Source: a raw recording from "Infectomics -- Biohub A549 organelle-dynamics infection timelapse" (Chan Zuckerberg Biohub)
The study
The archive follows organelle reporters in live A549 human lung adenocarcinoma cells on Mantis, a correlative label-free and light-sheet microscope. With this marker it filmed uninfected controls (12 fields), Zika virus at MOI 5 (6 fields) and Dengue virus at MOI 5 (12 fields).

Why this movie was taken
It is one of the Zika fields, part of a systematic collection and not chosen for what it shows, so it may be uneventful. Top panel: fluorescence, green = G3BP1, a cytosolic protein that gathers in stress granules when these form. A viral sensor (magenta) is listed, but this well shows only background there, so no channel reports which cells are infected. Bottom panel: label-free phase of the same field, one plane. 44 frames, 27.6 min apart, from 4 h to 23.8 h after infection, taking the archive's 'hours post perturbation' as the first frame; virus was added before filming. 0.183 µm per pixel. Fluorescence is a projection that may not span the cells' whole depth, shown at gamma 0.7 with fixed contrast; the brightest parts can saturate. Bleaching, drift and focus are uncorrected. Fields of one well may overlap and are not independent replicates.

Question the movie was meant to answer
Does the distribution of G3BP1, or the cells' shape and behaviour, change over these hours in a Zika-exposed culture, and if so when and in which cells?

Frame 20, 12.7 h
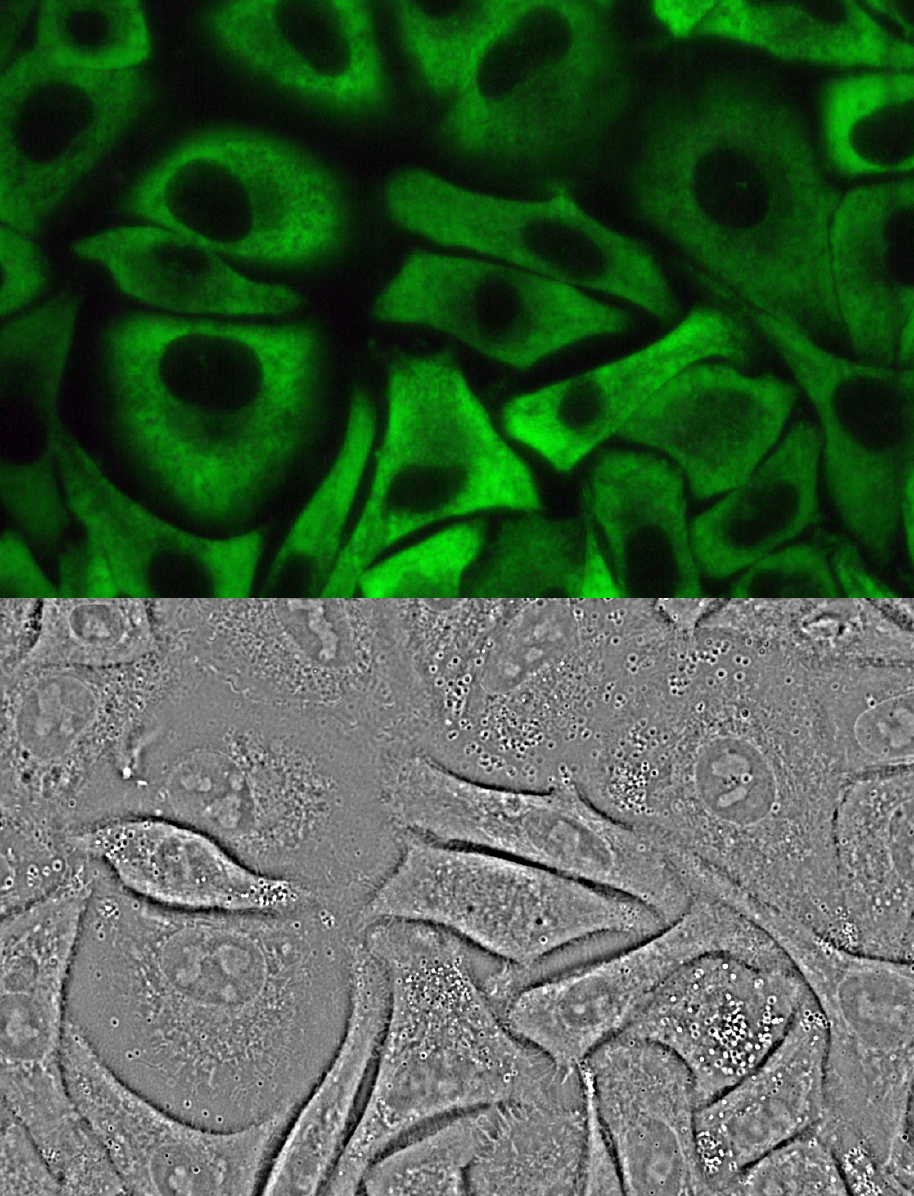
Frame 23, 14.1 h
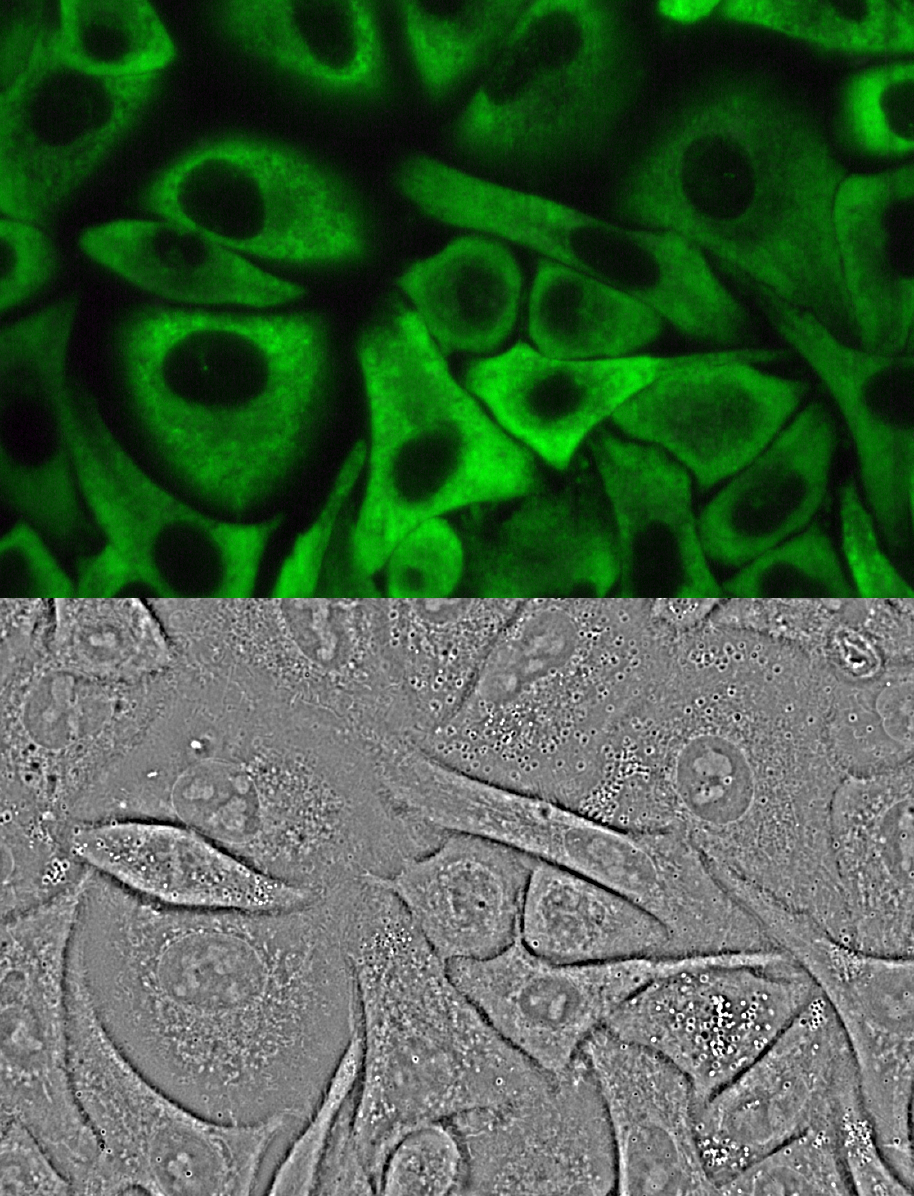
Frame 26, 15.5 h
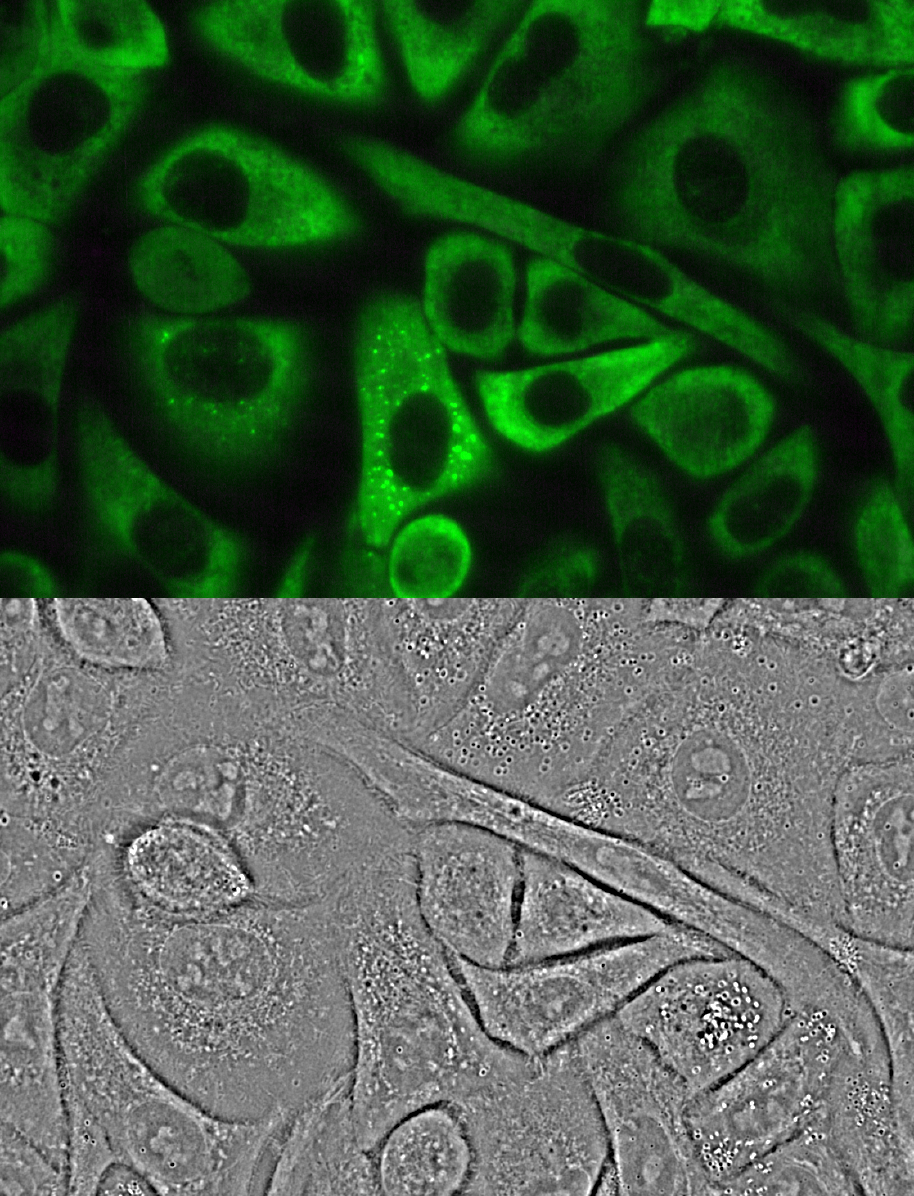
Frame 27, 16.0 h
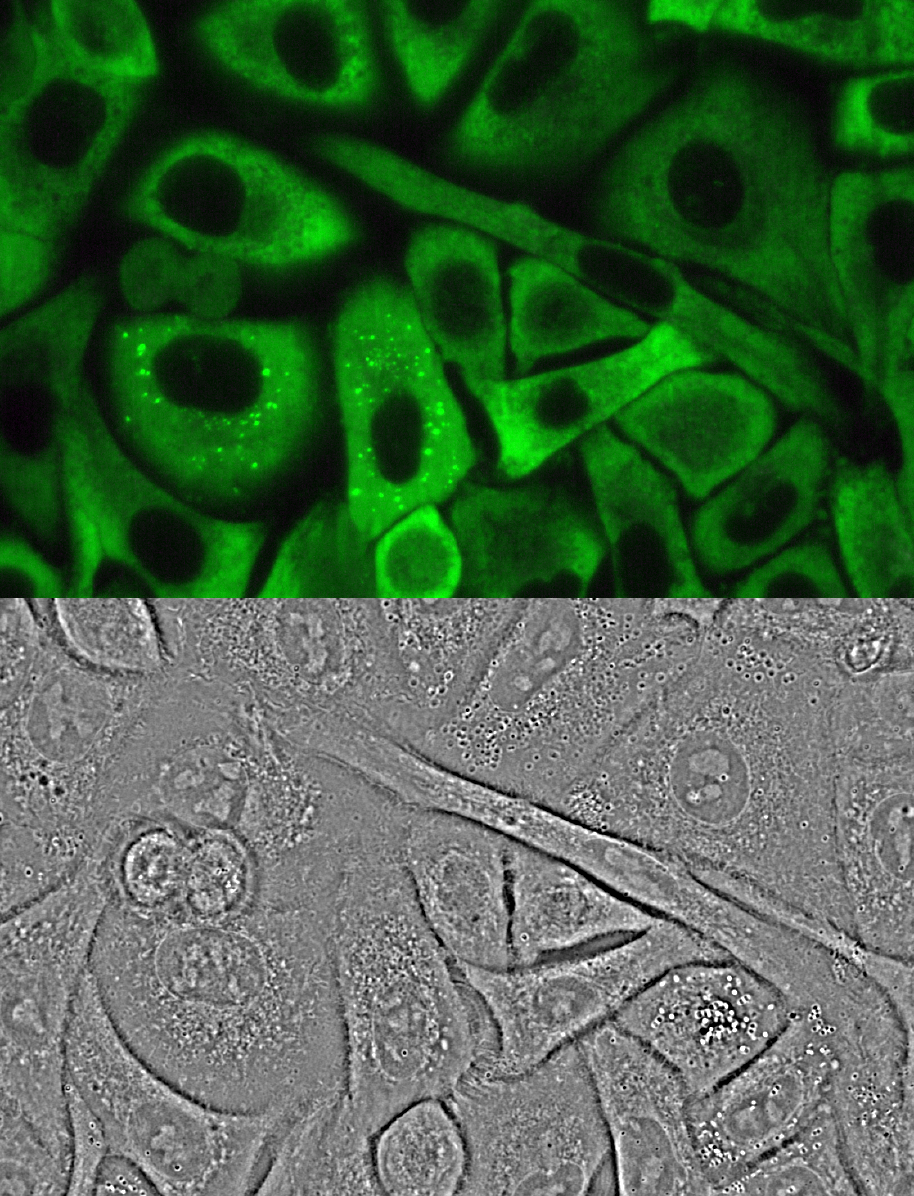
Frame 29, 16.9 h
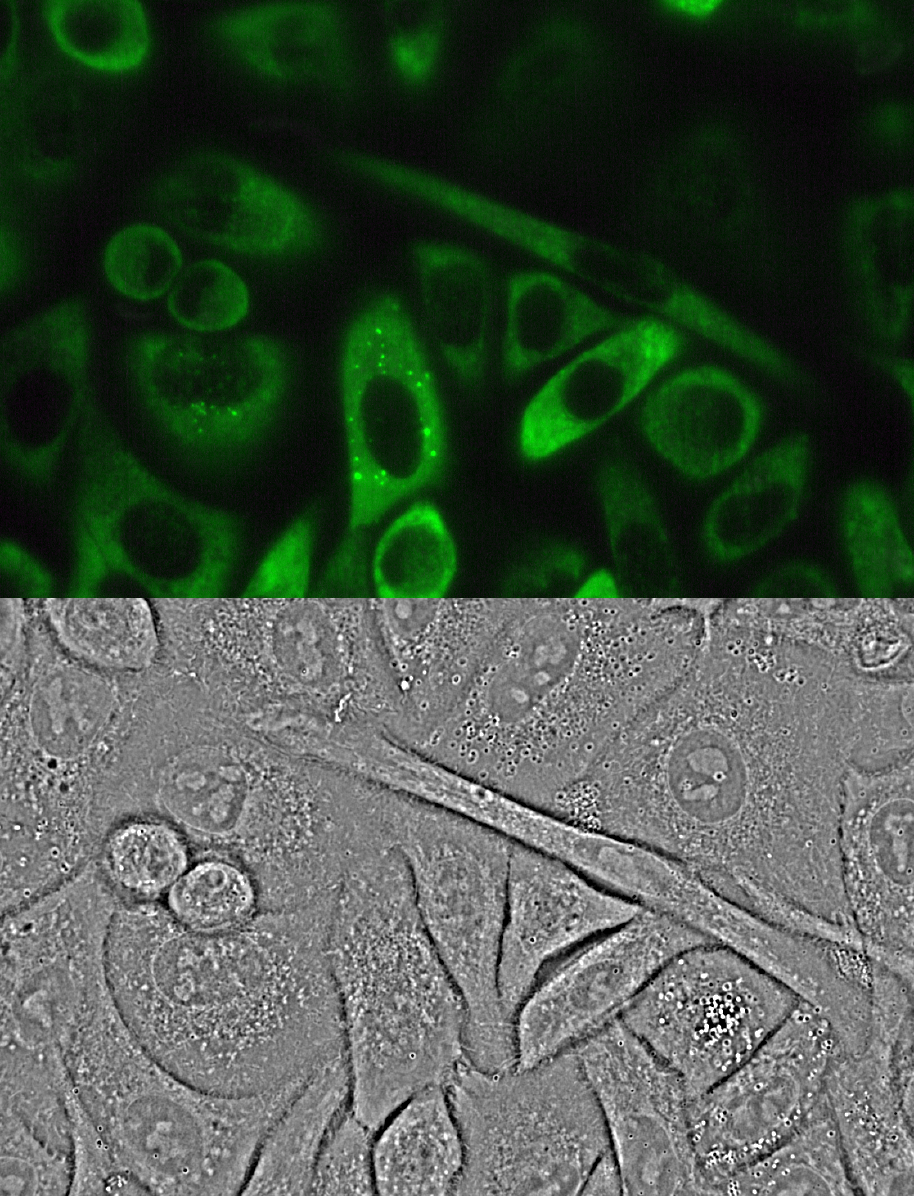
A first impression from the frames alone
Burst of many fine G3BP1 granules, then a sparser, coarser set that lasts nine hours. Seen: the cell is diffuse at 14.1 h and packed with very many fine puncta at 14.6 h. They are coarser and crowded beside the nucleus at 15.1 h. By 16.0-16.4 h there are fewer discrete granules in a smooth, still bright cytoplasm, and this state lasts to 23.8 h. The decline starts before the 16.9 h focus loss, in frames where neighbouring cells are well seen. Inference: this may be an acute translational shock that partly relaxes to a chronic set point. Granule fusion (coarsening) at constant condensed mass is the main alternative. The notes describe persistence but not this two-phase course.

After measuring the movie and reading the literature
Granule burst halves, then survivors grow
In one cell of a Zika-exposed culture about a hundred stress granules appeared within half an hour and only about half were left two hours later, together holding less of the marker protein, after which the remaining granules grew; the halving was clear in 3 of the 8 Zika-exposed cells measured.

Two limits come first. The movie is a projection that may miss part of the cell's depth, so whole-cell condensed mass, which the claim needs, could not be measured. Nothing marks infection or granule type.

The cell is diffuse at 14.1 h and holds about a hundred granules at 14.6 h, so the response appeared within one 27.6 min interval. Two detectors put the number at 96-137 in the first two granule frames and 54-62 at 16.4 h; it then stays at 36-62. Neighbours are as sharp as before while it falls, so the later focus loss is not the cause. The first reader's description is right, except that granules at 16.0-16.4 h are brighter rather than larger.

The reader asked whether condensed protein falls with the number (partial recovery) or stays constant (fusion). In these frames it falls: the share of G3BP1 in granules goes from 0.055-0.073 to 0.038-0.051. Later it is back at 0.058-0.089, in fewer and larger granules. That speaks against a lasting lower set point in this cell, but not decisively: total signal in the outline drops too, so absolute granule signal stays below the burst peak. Clipping is heaviest in the burst, and with every frame clipped equally the dip is shallower. The cell also changes shape at the same time, so projection could have made part of the dip.

Of 8 Zika-exposed cells measured in four fields of one well, 3 roughly halve their count. In the other two of these the granule share also falls, and in one it is still lower ten frames later without growth per granule. One cell keeps about 140 granules that only brighten; one mostly loses them; the large neighbour is erratic; two cannot be counted. Neither of 2 dengue-exposed cells follows the course: one regains its number, one dissolves. The uninfected field viewed shows no granules, which makes the virus a likely but untested cause.

The best reading is an overshoot with partial loss, followed in the target by regrowth (about 50%). Constant-mass coarsening, the described course after arsenicals, is less favoured (15%). RNase L-dependent bodies are possible (20%): RNase L can shrink granules in this way, but the smoothing of the cytoplasm is not stable and no marker is present. Geometry could account for it (15%).

The nearest paper opened follows granule assembly, disassembly and reassembly in live A549 cells after synthetic double-stranded RNA. What is left as new is a Zika-exposed time course in a few cells: an ordinary case of a known kind.

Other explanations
1. Coarsening (fusion or ripening) at constant condensed mass: about 15%. For: contrast rises in the target and field_B_2_002001; coalescence is the described course of stress granules. Against: share falls as the number halves; area is not larger then; in field_B_2_002001 signal per spot does not grow (15.1 to 12-16).
2. RNase L activity shrinking granules to RNase L-dependent bodies (RLBs), or RLBs throughout: about 20%. For: later granules are small and round in a smoother cytoplasm (texture 0.078 to 0.049 over frames 24-28); RNase L can shrink preformed granules to RLB size, and A549 cells make RLBs after dsRNA. Against: in A549 they usually form directly; texture is back at 0.064 at frame 34; granules later grow; no marker.
3. Depth, focus or cell-shape change: about 15%. For: the cell reshapes in the same frames, neighbour brightness falls from 0.31 to 0.26, and one thin projection can miss granules. Against: neighbour sharpness is flat and the contrast of the granules rises.
A lasting lower set point is part of the best reading only for field_B_2_002001 and perhaps the upper-right cell of field_B_2_000000; the target's share does not show it.

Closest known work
Nearest, PMC7008361 (opened in part): live A549 and U-2 OS cells after poly(I:C); per-cell assembly, disassembly and reassembly of granules in RNase L knockouts, RLB fusion, RNase L shrinking preformed granules. Differs: no Zika virus, and no per-cell number against condensed share in the passages read.
PMC3216988 (opened in part): many small granules form first and coalesce near the nucleus, with a live G3BP movie; HeLa cells and arsenicals, no virus.
PMC10830107 (opened in part): A549 and Zika; about 10% of Zika-infected cells contain stress granules at 24 h; fixed cells in the passages read.
PMC8177694 (opened in part): dengue-infected A549 cells often activate RNase L; fixed cells.
PMC6613768 (opened in part): Zika and stress granules by immunofluorescence; no time course in the passages read.
PMC13426940 (opened in part): adenovirus mutants give stress granules or RLBs in A549.
Left as new: only the single-cell time course under Zika exposure.

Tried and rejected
Whole-field spot counts: texture gives hundreds of false spots even in the control, so they cannot serve as a null and were dropped. Blur as the cause of the fall: simulated; it lowers granule signal, but the real granules gain contrast. Saturated clusters as the source of the dip: excluded, dip remains; with all frames clipped at 0.8 the dip is shallower (0.029, 0.038, 0.043, 0.027, 0.042 at frames 24-28) and the late values exceed the burst. My first reading, coarsening as the main process, was dropped because share and number fall together, area is not larger at the halving, and the share falls in both repeat cells. Box measurements in other cells include edges and neighbours, so their shares are rough. A check returned no output and was rerun as a check. Frames 29-30 and 39 are out of focus and not relied on.

